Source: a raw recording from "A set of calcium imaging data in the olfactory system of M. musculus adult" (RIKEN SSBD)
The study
Two-photon GCaMP calcium imaging in living adult mice, at several stages of the olfactory system: sensory neuron cell bodies, their axon terminals in olfactory bulb glomeruli, and mitral/tufted cells. The recordings compare activity during nasal airflow and during odors at several dilutions.

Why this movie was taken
It is one of a series of repeated trials at airflow rates 50, 100 and 300 (probably mL/min) in the same field, anterior2. This is rate 50, trial 1. GCaMP (variant not recorded) is in olfactory sensory neuron axon terminals in glomeruli. Both panels show the same 509 x 509 µm field, 1.99 µm per pixel. Left, gray: fluorescence, lightly smoothed. Right: dF/F against the mean of 0-9 s, blurred; black no change, red +12%, yellow +32%, white +60% or more, blue -10%, cyan -20%. There are 104 frames, 0.429 s apart, from 0.0 to 44.2 s, each a 3-frame running mean. Stimulus times are not recorded; an onset near 13 s is only inferred from sampled trials of the series. There is no breathing trace and no motion or bleaching correction. The scan is too slow to resolve sniffs, and fast flicker or banding may be aliasing.

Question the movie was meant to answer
Does calcium in the sensory axon terminals change during nasal airflow at this rate, and if so where and when?

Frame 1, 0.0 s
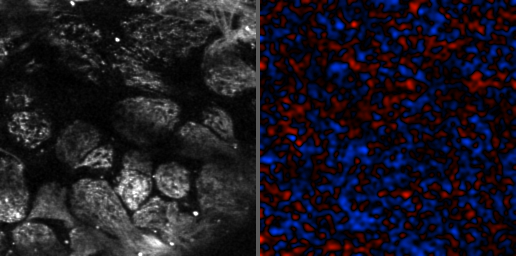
Olfactory sensory neurons send their axons from the nose to the surface of the bulb, where they end in glomeruli, seen here as rounded, finely textured territories roughly 60-130 µm across. Streaming fibres beside and between some of them are probably axon bundles of the nerve layer. The dark gaps hold structures without GCaMP, probably juxtaglomerular cells, glia and vessels.

From other work, axons carrying the same odorant receptor converge on the same glomeruli, so each one reports one receptor type. Spikes reaching the terminals open voltage-gated calcium channels; the calcium releases glutamate onto mitral, tufted and juxtaglomerular cells, while GABA and dopamine feedback restrains release. GCaMP reports that presynaptic calcium, not the release itself. Many sensory neurons also respond to air pressure through the cAMP cascade used for odors, so airflow alone could drive some glomeruli. Trace odorants in the air could do so too.

The terminals now appear to be at baseline. Their brightness differs between glomeruli, but that mixes indicator level, axon density and focal depth with resting calcium. The dF/F signal is a fine mixture of small rises and falls, mostly within about 10%, and no glomerulus is filled by a coherent change, so I read it as mostly noise rather than evoked activity.

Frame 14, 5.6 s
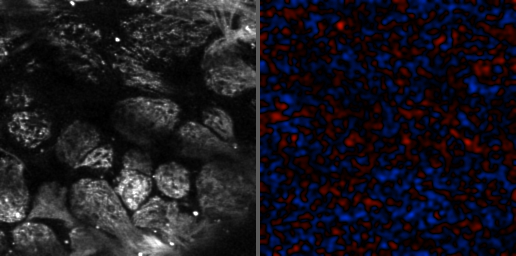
The sensory terminals stay at rest: no glomerulus fills with a coherent calcium rise between 0 and 5.6 s, and the small patchwork of dF/F changes rearranges from moment to moment. Glomeruli and axon bundles keep their shape and place, so the same terminals are being followed.

The one departure is a faint rise, only about 1% when averaged across a zone, around 3.9-4.7 s. It spreads in broad horizontal zones across the lower glomeruli and the upper fibre layer, and is gone by 5.6 s. It crosses glomerular borders and the gaps between them, which argues against activation of axons of one receptor type. Weak breathing-driven input shared by many glomeruli, sampled at different phases as the scan moves down the field, could look like this, but so could slight tissue movement; without a breathing trace I cannot separate them. This sets the background that any airflow response must exceed.

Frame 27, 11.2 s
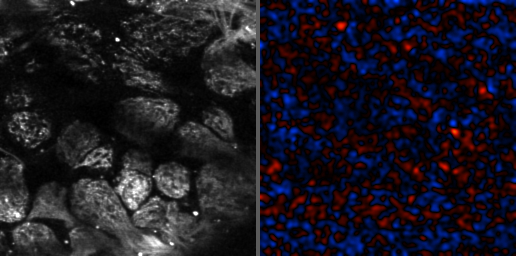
The sensory axon terminals remain at rest through 11.2 s, with no glomerulus filling with a sustained calcium rise. The last three views, 9.4-11.2 s, fall after the 0-9 s reference period yet still scatter around zero, so resting presynaptic calcium and indicator brightness have neither climbed nor bleached noticeably.

The weak horizontal zones return across the upper fibre layer and lower glomeruli around 8.6 s, again below about 1% on average, while by 11.2 s the lowest zone is slightly below rest. Their recurrence at shifting levels, a few seconds apart, fits a rhythm sampled at different phases, probably breathing, but does not show whether it is sensory input or tissue movement. A few brighter spots near the borders of glomeruli on one side are small, and some have a fall right beside them, which suggests slight displacement more than terminal activation. Airflow-evoked input is therefore not yet detectable, consistent with an onset still to come.

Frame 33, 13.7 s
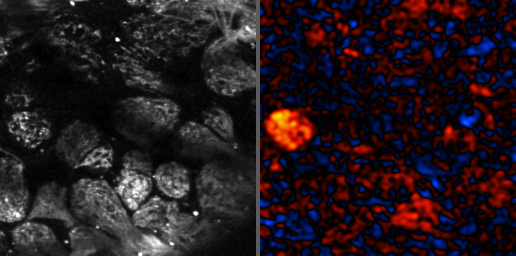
Axon terminals in one glomerulus now take up calcium strongly, probably because the sensory neurons feeding it have begun firing to the airflow. The compact, mesh-textured glomerulus near one side sat at or slightly below baseline from 11.6 s, showed at most a faint patch at 13.3 s, then filled to its border at 13.7 s, averaging about +16%. Its outline is steady and no matching fall flanks it, so this is activation, not displacement. The running mean blurs the onset and may dilute the rise.

Other axons start almost together but more weakly: a streaked glomerulus in the lower cluster averages about +7%, a short fibre-layer streak and terminals or fibres at the upper edge about +5%, and a large dim side glomerulus about +3%. These rises sit in fixed places rather than in drifting zones.

Most glomeruli, including brighter neighbours, stay near baseline. Axons of particular receptor types may be more sensitive to pressure, or may bind a trace odorant in the air; this trial cannot separate these. In other work about half of glomeruli respond to airflow, with receptor-dependent strength [PMC13116878]. The mesh-textured glomerulus rises at the same time in the three other trials at this rate, which makes a spontaneous burst unlikely.

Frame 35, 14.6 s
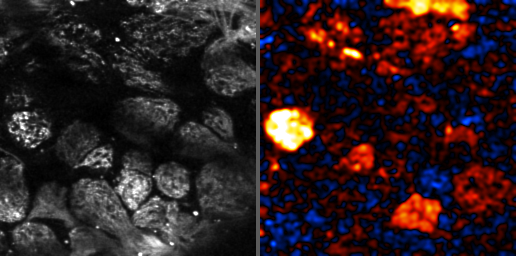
Several groups of sensory axons now take up calcium together, so nasal input is recruiting a distinct subset of glomeruli rather than one. The mesh-textured glomerulus climbs to about +50% on average, with much of it near or above +60%, in 0.9 s, and its terminals visibly brighten. Calcium entry probably outpaces clearance as spikes arrive, although indicator kinetics and the running mean stretch this rise.

The streaked lower glomerulus strengthens to roughly +15-20%. A small wedge-shaped glomerulus joins at about +10-15%, and the large dim one at the side stays weaker, near +5%. Terminals or fibres at the upper edge reach about +25-35% and are still climbing, while a short streak nearby looks like a few strongly active axons.

Many adjacent glomeruli stay flat, and a round one dips by about 4%, too weakly to establish suppression. This graded, selective recruitment argues against movement and supports an airflow response, though pressure and trace odorants remain inseparable.

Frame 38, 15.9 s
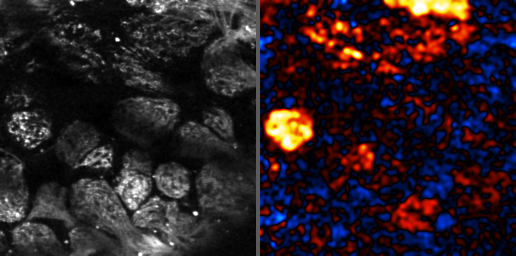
The recruited sensory axons now diverge: presynaptic calcium is falling in most responding glomeruli while it still climbs at the upper edge. The mesh-textured glomerulus slips from about +50% to +37% on average, the streaked lower one from about +15% to +7%, and the large dim one breaks into faint patches. The wedge-shaped glomerulus weakens less, and the short fibre-layer streak eases from its peak. The upper-edge terminals or fibres instead rise by nearly half, from about +25% to +36%, so the input has not simply ended everywhere.

Clearance therefore probably exceeds calcium entry in the fading terminals. Sensory neurons may be adapting in the nose, or GABA and dopamine feedback may be limiting calcium entry; terminal calcium alone cannot distinguish these. A falling stimulus alone would not explain terminals that are still climbing.

The round glomerulus keeps its slight dip through 15.4 s, which makes flicker less likely, but by 15.9 s it merges with similar small falls around it. Suppression thus remains unproven there.

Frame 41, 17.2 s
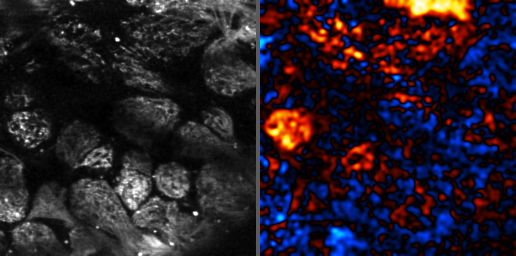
Calcium keeps draining from some of the recruited sensory terminals while others hold more of it, so the decline follows a different course in each glomerulus. The mesh-textured glomerulus drops steadily from about +37% to +19% on average, and the streaked lower one breaks up almost into background. The wedge-shaped glomerulus eases to about +7%, with stronger spots mainly around its border. The upper-edge terminals or fibres pass their peak near 16.3 s and begin to fall, still above +30%; the short fibre-layer streak loses about a third of its rise.

Indicator decay and a uniformly ending stimulus would not easily explain such unequal loss. Faster adaptation or stronger presynaptic inhibition in some axon groups is more likely, but the frames cannot separate these.

A new event starts in a dim lowermost glomerulus: its signal drops from near rest at 15.4 s to about -9% at 17.2 s, in a compact patch confined to that territory. Its sensory axons may be losing tonic calcium. Elsewhere, a rise along the large oval glomerulus's rim, paired with a fall just inside it, suggests slight tissue displacement, so I do not read the weak spread-out falls as inhibition. The round glomerulus's dip has become patchy, further weakening the case for suppression there.

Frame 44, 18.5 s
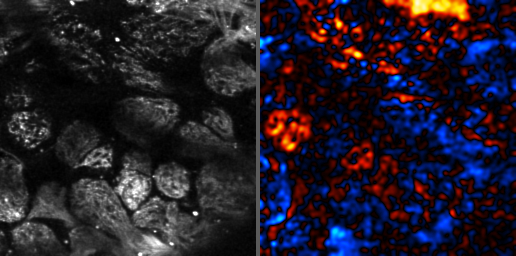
Presynaptic calcium keeps draining from the mesh-textured glomerulus, but more slowly, and the upper-edge axons are now clearly losing theirs too. The mesh-textured glomerulus falls from about +19% to +10% on average, with gaps opening near baseline and a few spots along the lower and outer border stronger. These spots persist in place, so some terminals probably keep more calcium than others even though they presumably share one receptor type; differing axon firing or local inhibition could cause this, as could uneven focus.

The wedge-shaped glomerulus stays slightly raised, around +5%, as a ring. The upper-edge terminals or fibres remain the most active group but decline to about +26%. The brightest fibre-layer streaks persist while weaker rises around them thin out.

The lowermost dim glomerulus holds its fall near -10% without any flanking rise, and its internal texture keeps its pattern while dimming. This resembles reduced tonic calcium in its axons more than displacement. The large side glomerulus instead shows a fall bordered by a thin rise along its rim, resembling the oval one, which favours slow tissue drift there.

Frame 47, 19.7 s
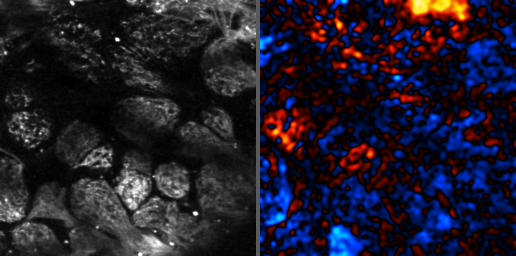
Calcium in the mesh-textured glomerulus now levels off above rest, so these sensory axons seem to be moving from a large early response to a weaker sustained one. Its rise averages about +7%, with stronger spots toward its outer side and the inner part thinning. Continued calcium entry probably balances clearance there, because indicator decay alone should have kept falling, although a slow tail could contribute.

The wedge-shaped glomerulus holds its ring near +5-6%, with one spot at its inner corner strengthening slightly. The upper-edge terminals or fibres keep sinking, to about +22%, and the main fibre-layer streak weakens to about +11%. Input to these axons has declined but probably not ended.

The fall in the dim lowermost glomerulus deepens to about -12% on average, with parts near -15 to -20%, and now fills the whole visible territory up to its border. The same glomerulus falls over the same interval in the three other trials at this rate. Such a repeatable, bordered loss favours suppression of tonically active axons, through less firing in the nose or presynaptic inhibition, over random drift. An airflow-locked focus change is not fully excluded. The unchanged fall-and-rim pair in the large side glomerulus still looks like displacement.

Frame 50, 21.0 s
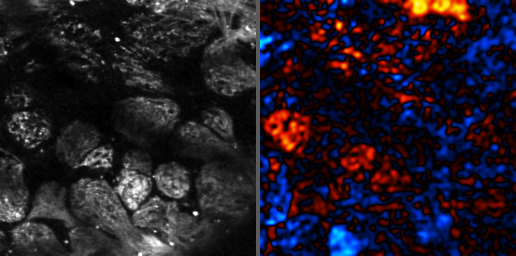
Calcium is no longer draining from the mesh-textured and wedge-shaped glomeruli and may be recovering slightly, which supports a sustained phase of input there rather than a slow indicator tail. The mesh-textured glomerulus fills back in from about +7% to +10%. The wedge-shaped one changes from a ring to a more nearly filled territory at about +7%. The upper-edge terminals or fibres stay raised near +20% and the fibre-layer streaks persist weakly.

The brightest glomerulus, just below the wedge, gains a patchy rise that builds in place from 20.2 to 21.0 s, averaging only about +3% across its upper part. Its axons may be joining late, through weaker or slower-building input. However, faint horizontal zones now cross several lower glomeruli and resemble the pre-stimulus background, so breathing-linked input or slight movement could explain part of these small gains.

The lowermost glomerulus keeps its fall of about -13% across its territory, consistent with continuing suppression, while the side glomerulus keeps its fall-and-rim pair.

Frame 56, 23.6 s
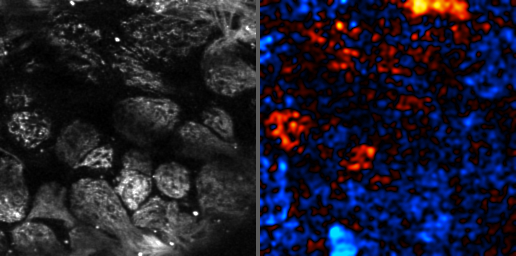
The recruited sensory axons pass through a brief, shared swell of activity and then weaken again. The wedge-shaped glomerulus rises from about +7% to +9% at 21.9 s, and the mesh-textured one holds about +10%; by 23.6 s both are back near +7%. The fibre-layer streak swells and thins in the same way, and the upper-edge terminals or fibres slip from about +20% to +17%. A shared drive, perhaps breathing-modulated, fits these parallel changes better than independent sustained levels.

The brightest glomerulus does not join a sustained group: its weak rise holds until about 22.3 s, then disappears by 23.6 s. This weakens my late-recruitment reading; brief weak input or breathing-linked background remains possible.

From 22.3 s, a shallow fall of mostly 2-5% spreads across the lower glomeruli, including the round one, and the gaps between them. Ignoring glomerular borders, it suggests focus drift or perhaps altered blood volume absorbing light more than receptor-specific suppression. The glomerulus beneath the converging fibre bundles also sits about 3% below rest. The lowermost fall is different: it reaches about -15%, fills one glomerulus and ends at its border, so suppression of those axons remains the better reading.

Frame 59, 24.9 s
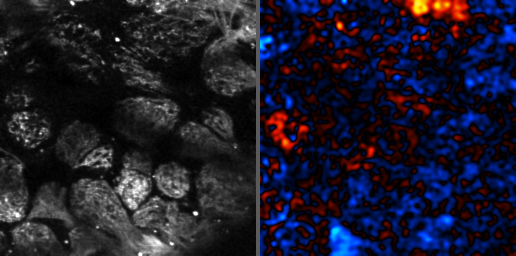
Presynaptic calcium falls together in the responding axons, probably because the airflow has just stopped. The wedge-shaped glomerulus drops from about +7% to +3%, the mesh-textured one from +7% to +5%, and the fibre-layer streak from about +7% to +3%. The upper-edge terminals or fibres ease from +17% to +13%, now little more than a third of their peak. In this field at rate 300, where the mesh-textured glomerulus stays strongly active, it collapses at about 24-24.5 s, which places the likely end of a roughly 10-s airflow here. The shared decline therefore fits ending input, with each group clearing its calcium at its own pace.

The mesh-textured glomerulus keeps its outer side more raised than its inner part. Since these axons presumably share a receptor type, uneven local calcium entry or slight focus drift could explain that split.

The shallow fall among the lower glomeruli partly lifts toward one side, and faint rises cross several borders there. This reversal argues against bleaching as its main cause and favours movement, blood-volume changes or breathing-linked background. The lowermost fall begins to ease from its deepest point, from about -15% to -12%, as expected if airflow had been suppressing those axons.

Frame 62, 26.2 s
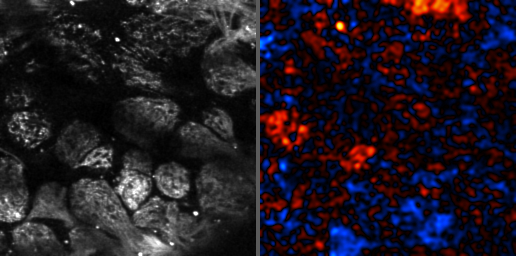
Presynaptic calcium climbs back in the wedge-shaped glomerulus, so its axons are still being driven, probably after the airflow itself has ended. Its rise rebuilds stepwise from about +3% to +9%, strongest at the inner corner. The mesh-textured glomerulus partly refills its thinned inner side, averaging about +7%, which argues against a fixed split among its axons. Both may receive fluctuating input, perhaps breathing-modulated firing that the slow scan samples as a slower wave. A faint field-wide lift of a few percent accompanies the recovery and may contribute, but is too small to explain all of the wedge's gain.

The upper-edge terminals or fibres sink further to about +11%, less than a third of their peak. One fibre-layer spot strengthens, though small falls beside it make displacement possible.

The lowermost glomerulus recovers quickly, from about -12% to -7%. Recovery soon after the probable end of airflow fits release from airflow-linked suppression, although a focus shift tied to the airflow would reverse too. The glomerulus beneath the converging fibre bundles climbs back from about -3% toward rest.

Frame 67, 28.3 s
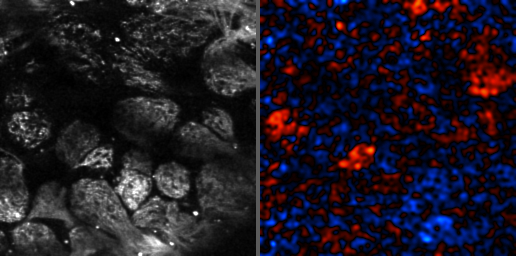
Axon terminals in another large glomerulus, the one beneath the converging fibre bundles, now take up calcium, 13-14 s after the first responses and about 3 s after the probable end of airflow. After sitting slightly below rest, they show scattered patches at 27.0-27.5 s, then build in place to about +9% through the densely textured lower part at 28.3 s, more weakly above. No matching fall flanks the rise, so late firing by these sensory neurons is likelier than displacement. The same glomerulus begins rising at about 27-29 s in the three other trials at this rate, so a chance spontaneous burst is unlikely; a response to airflow ending or a slow-building input fits better.

The upper-edge terminals or fibres complete their long decline from the 16 s peak, down to about +4-5%, and the strong fibre-layer spot fades too. The wedge-shaped glomerulus holds near +9%, while the mesh-textured one thins again on its inner side.

The lowermost glomerulus returns to rest by about 27.9 s, which excludes bleaching and fits release from suppression. A rim rise paired with an inner fall in a small side glomerulus suggests slight tissue movement continues.

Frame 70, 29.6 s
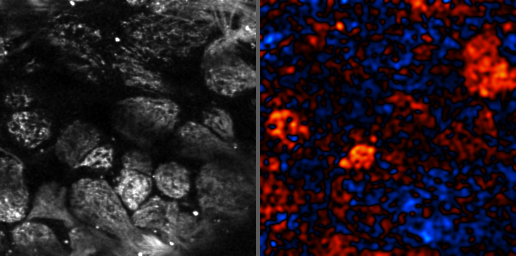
Sensory axons in the late-responding glomerulus beneath the converging fibre bundles are now recruited throughout. Presynaptic calcium builds frame by frame, filling the territory to its border by 29.2 s, and averages about +10% by 29.6 s with stronger spots in the lower part. Its upper part lags, then catches up. This steady filling without a flanking fall strengthens the case for late firing over displacement and makes a very brief burst less likely.

The wedge-shaped glomerulus also gains, from about +9% to +15%, but the mesh-textured one barely changes, from +5% to +7%, and the upper-edge terminals or fibres do not recover. A uniform increase in airflow or breathing drive therefore fits poorly; only some axon groups gain.

The lowermost glomerulus, depressed until about 26 s, now sits about 4% above its starting level, which could be a small rebound. Weak rises persist in the large oval glomerulus and its two neighbours. They partly follow these territories, so weak recruitment is possible, but similar patchy gains in the large side glomerulus, where I suspected drift, keep this uncertain. A shallow fall persists among the lower glomeruli, still crossing their borders.

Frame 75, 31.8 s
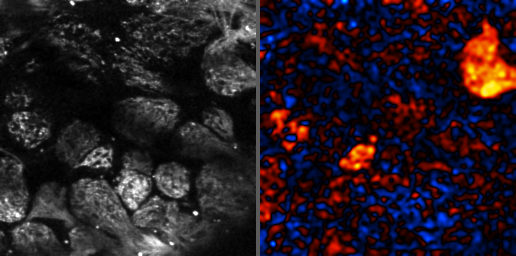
Presynaptic calcium keeps accumulating in the late-responding glomerulus beneath the converging fibre bundles, so drive to its sensory axons is probably still growing. Its rise doubles from about +10% to +20% on average, roughly 4% per second, with the lower border passing +35%, while its outline stays fixed. A narrow extension grows toward the converging fibres, probably active axons entering the glomerulus. This ramp has now lasted over 4 s, whereas the mesh-textured glomerulus needed about 1 s to peak, which suggests progressive recruitment or rising firing rates rather than one synchronous burst. Weakening presynaptic inhibition could also contribute.

The mesh-textured glomerulus stays in separate patches near +6% and the wedge-shaped one strengthens slightly to about +17%. The groups diverge, so a shared increase in airflow or breathing cannot be the whole explanation.

A weak rise persists at one end of the large oval glomerulus without growing, leaving partial recruitment or focus drift possible. The fall among lower glomeruli becomes shallower and patchier, still unlike receptor-specific suppression.

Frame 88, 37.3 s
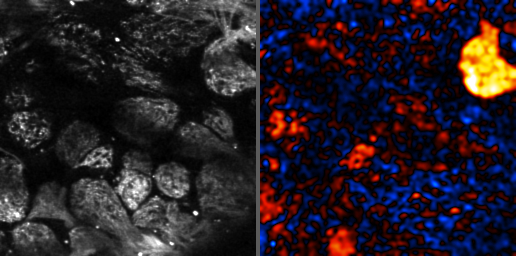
Sensory axons in the late-responding glomerulus now reach a high plateau after a ramp of roughly 8-9 s, so calcium entry and clearance are probably coming into balance. Their rise climbs from about +20% to +35% on average by 35.6 s, with the lower outer border near +60%, then eases only slightly through 37.3 s. The extension toward the converging fibres stays active, consistent with sustained firing in incoming axons. GCaMP saturation could also flatten the rise, but the lower values across most of the territory make that less likely.

The wedge-shaped glomerulus fluctuates near +13-18% and then weakens to about +10%, while the mesh-textured one fluctuates without net gain, so the groups keep diverging.

The lowermost glomerulus, the same one that fell during the probable airflow period, now gains a compact rise of about +10%, strongest in its lower part. A rebound of its axons after suppression is possible, though focus drift could add to it. A small glomerulus beside the plateauing one shows a recurring patch of fall; lateral presynaptic inhibition is conceivable, but earlier signs of displacement there leave it unproven.

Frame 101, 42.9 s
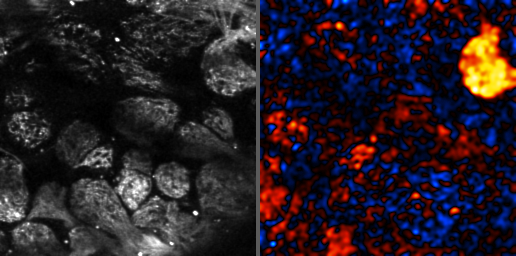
The sensory axons in the late-responding glomerulus now pass their peak, and their presynaptic calcium begins to decline slowly. The territory holds near +33% on average until about 40 s, then eases to about +30% by 42.9 s. The lower part falls from about +40% to +35%, and the extension toward the converging fibres from about +22% to +16%. Input has probably weakened rather than stopped. Adaptation in the nose, presynaptic inhibition or a falling stimulus could each explain it. The balance I proposed at 37.3 s was therefore brief.

The wedge-shaped glomerulus swells to about +13% near 39.5 s and returns to about +9%, and the mesh-textured one keeps patches averaging near +5%, without a clear trend. Weak rises of a few percent stay in one end of the large oval glomerulus and in an elongated neighbour. Their persistence within these territories makes weak recruitment somewhat more plausible, though focus drift remains possible. The rise in the lowermost glomerulus, the one that fell earlier, also persists near +8%, as a slow rebound might. The small glomerulus's patch of fall still does not fill it, so inhibition there remains unproven.

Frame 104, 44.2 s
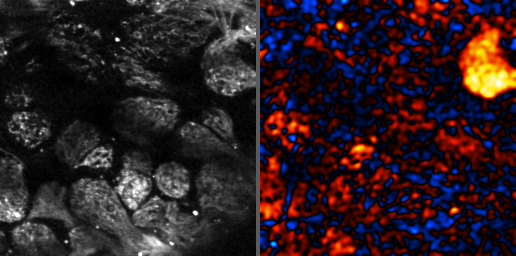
Sensory axons in the late-responding glomerulus now change unevenly rather than losing calcium everywhere. Its upper part eases from about +28% to +24% and the extension toward the converging fibres to about +14%, while the lower part recovers from about +35% to +40%; the territory as a whole stays near +31%. Drive is probably still present, with uneven axon firing, local inhibition or slight focus drift setting the difference.

The wedge-shaped glomerulus regains slightly to about +11%, most along its upper side, and the mesh-textured one stays near +6%, so these axons are probably still being driven. The elongated neighbour fills more evenly to about +5%, favouring weak recruitment, but a faint lift across the lower glomeruli and gaps could contribute. The lowermost rise becomes patchier.

The movie ends before recovery. It shows selective calcium rises beginning near the inferred onset: a fast peak with a small plateau, slower decays, and a ramp delayed by about 14 s, plus a fall confined to one lowermost glomerulus. One trial without stimulus or breathing times cannot assign them all to airflow, but their repetition at the same times in the other trials at this rate shows they are time-locked rather than spontaneous.

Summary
Sensory neurons in the nose send axons to glomeruli, each of which normally collects axons expressing one odorant receptor. Spikes open calcium channels in their terminals, so GCaMP reports presynaptic input, shaped by GABA and dopamine feedback.

Until about 13 s the terminals stayed near rest, with only weak fluctuations crossing glomerular borders. At 13.7 s calcium filled the mesh-textured glomerulus, averaging about +50% at 14.6 s, then fell to a plateau of about +7-10% from 18.5 s. Upper-edge terminals or fibres peaked later, at about +36% near 16.3 s, then declined steadily to about +20% at 21 s and +4% at 28.3 s. The wedge-shaped glomerulus responded modestly and fluctuated to the end, while the streaked lower one faded by 17.2 s. A dim lowermost glomerulus fell from 16 s to about -15% at 23.6 s, recovered by 28 s and then overshot. From 27 s, the glomerulus beneath the converging fibres ramped to about +35% by 35.6 s, then eased slowly after about 40 s. Many neighbours stayed near baseline. Fall-and-rim pairs elsewhere suggest slight tissue drift.

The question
Yes, in a selected subset of sensory axon terminals. Baseline at 0.0 s contrasts with 15.9 s, when the mesh-textured, wedge-shaped and streaked lower glomeruli and the upper-edge group are raised. In all four trials at this rate the mesh-textured glomerulus starts at 13.7 s and peaks at about +47-53%, so the response is time-locked rather than spontaneous. At rate 300 in the same field its sustained response collapses at about 24-24.5 s, which suggests airflow lasts roughly from 13.5 to 24 s. By that reading the responses at 21.0 s occur during airflow, whereas the late glomerulus, dominant by 31.8 s and still so at 44.2 s, rises after it.

Stimulus times and breathing are unrecorded, so the airflow period is inferred. The movie cannot separate pressure from trace odorants. Single trials at rates 100 and 300 hint at rate dependence but are too few to define it.

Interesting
1. The late glomerulus starts 13-14 s after the others, about 3 s after the probable end of airflow. It ramps alike in all four trials at this rate, yet stays below +5% in the single trials at rates 100 and 300. An off-response or rebound is plausible, since it sat slightly below rest beforehand, but an odor released at valve closing or slow recruitment could also do it. I am confident of the timing and repeatability, not of the cause. Varying airflow duration with logged valve times would test it.

2. The lowermost glomerulus loses signal across its whole visible territory during probable airflow, by about 12% on average in each of the four trials and more at rate 300, then recovers. Its fine texture dims without rearranging, so suppression of tonically active axons is more likely than displacement, with moderate confidence. Tonic sensory firing that could be reduced is known in mice [PMC13116878]. Airflow-locked focus or blood-volume changes should be tested with a calcium-insensitive label, and blocking GABA-B and D2 receptors would separate presynaptic inhibition from less firing in the nose.

3. Glomeruli follow different time courses: fast peak then small plateau, slower decay, or delayed ramp. Receptor-dependent adaptation or presynaptic inhibition could set these. I am confident that they differ, but not why. Imaging axons in the nose together with their terminals would help; filtered, odor-free air would test for trace odorants.

4. Stronger spots persist for several seconds inside the mesh-textured glomerulus, though its axons presumably share a receptor. Subsets of axons may differ in firing or local inhibition, but uneven focus could contribute, so confidence is low. Faster volumetric imaging with motion correction would test it.

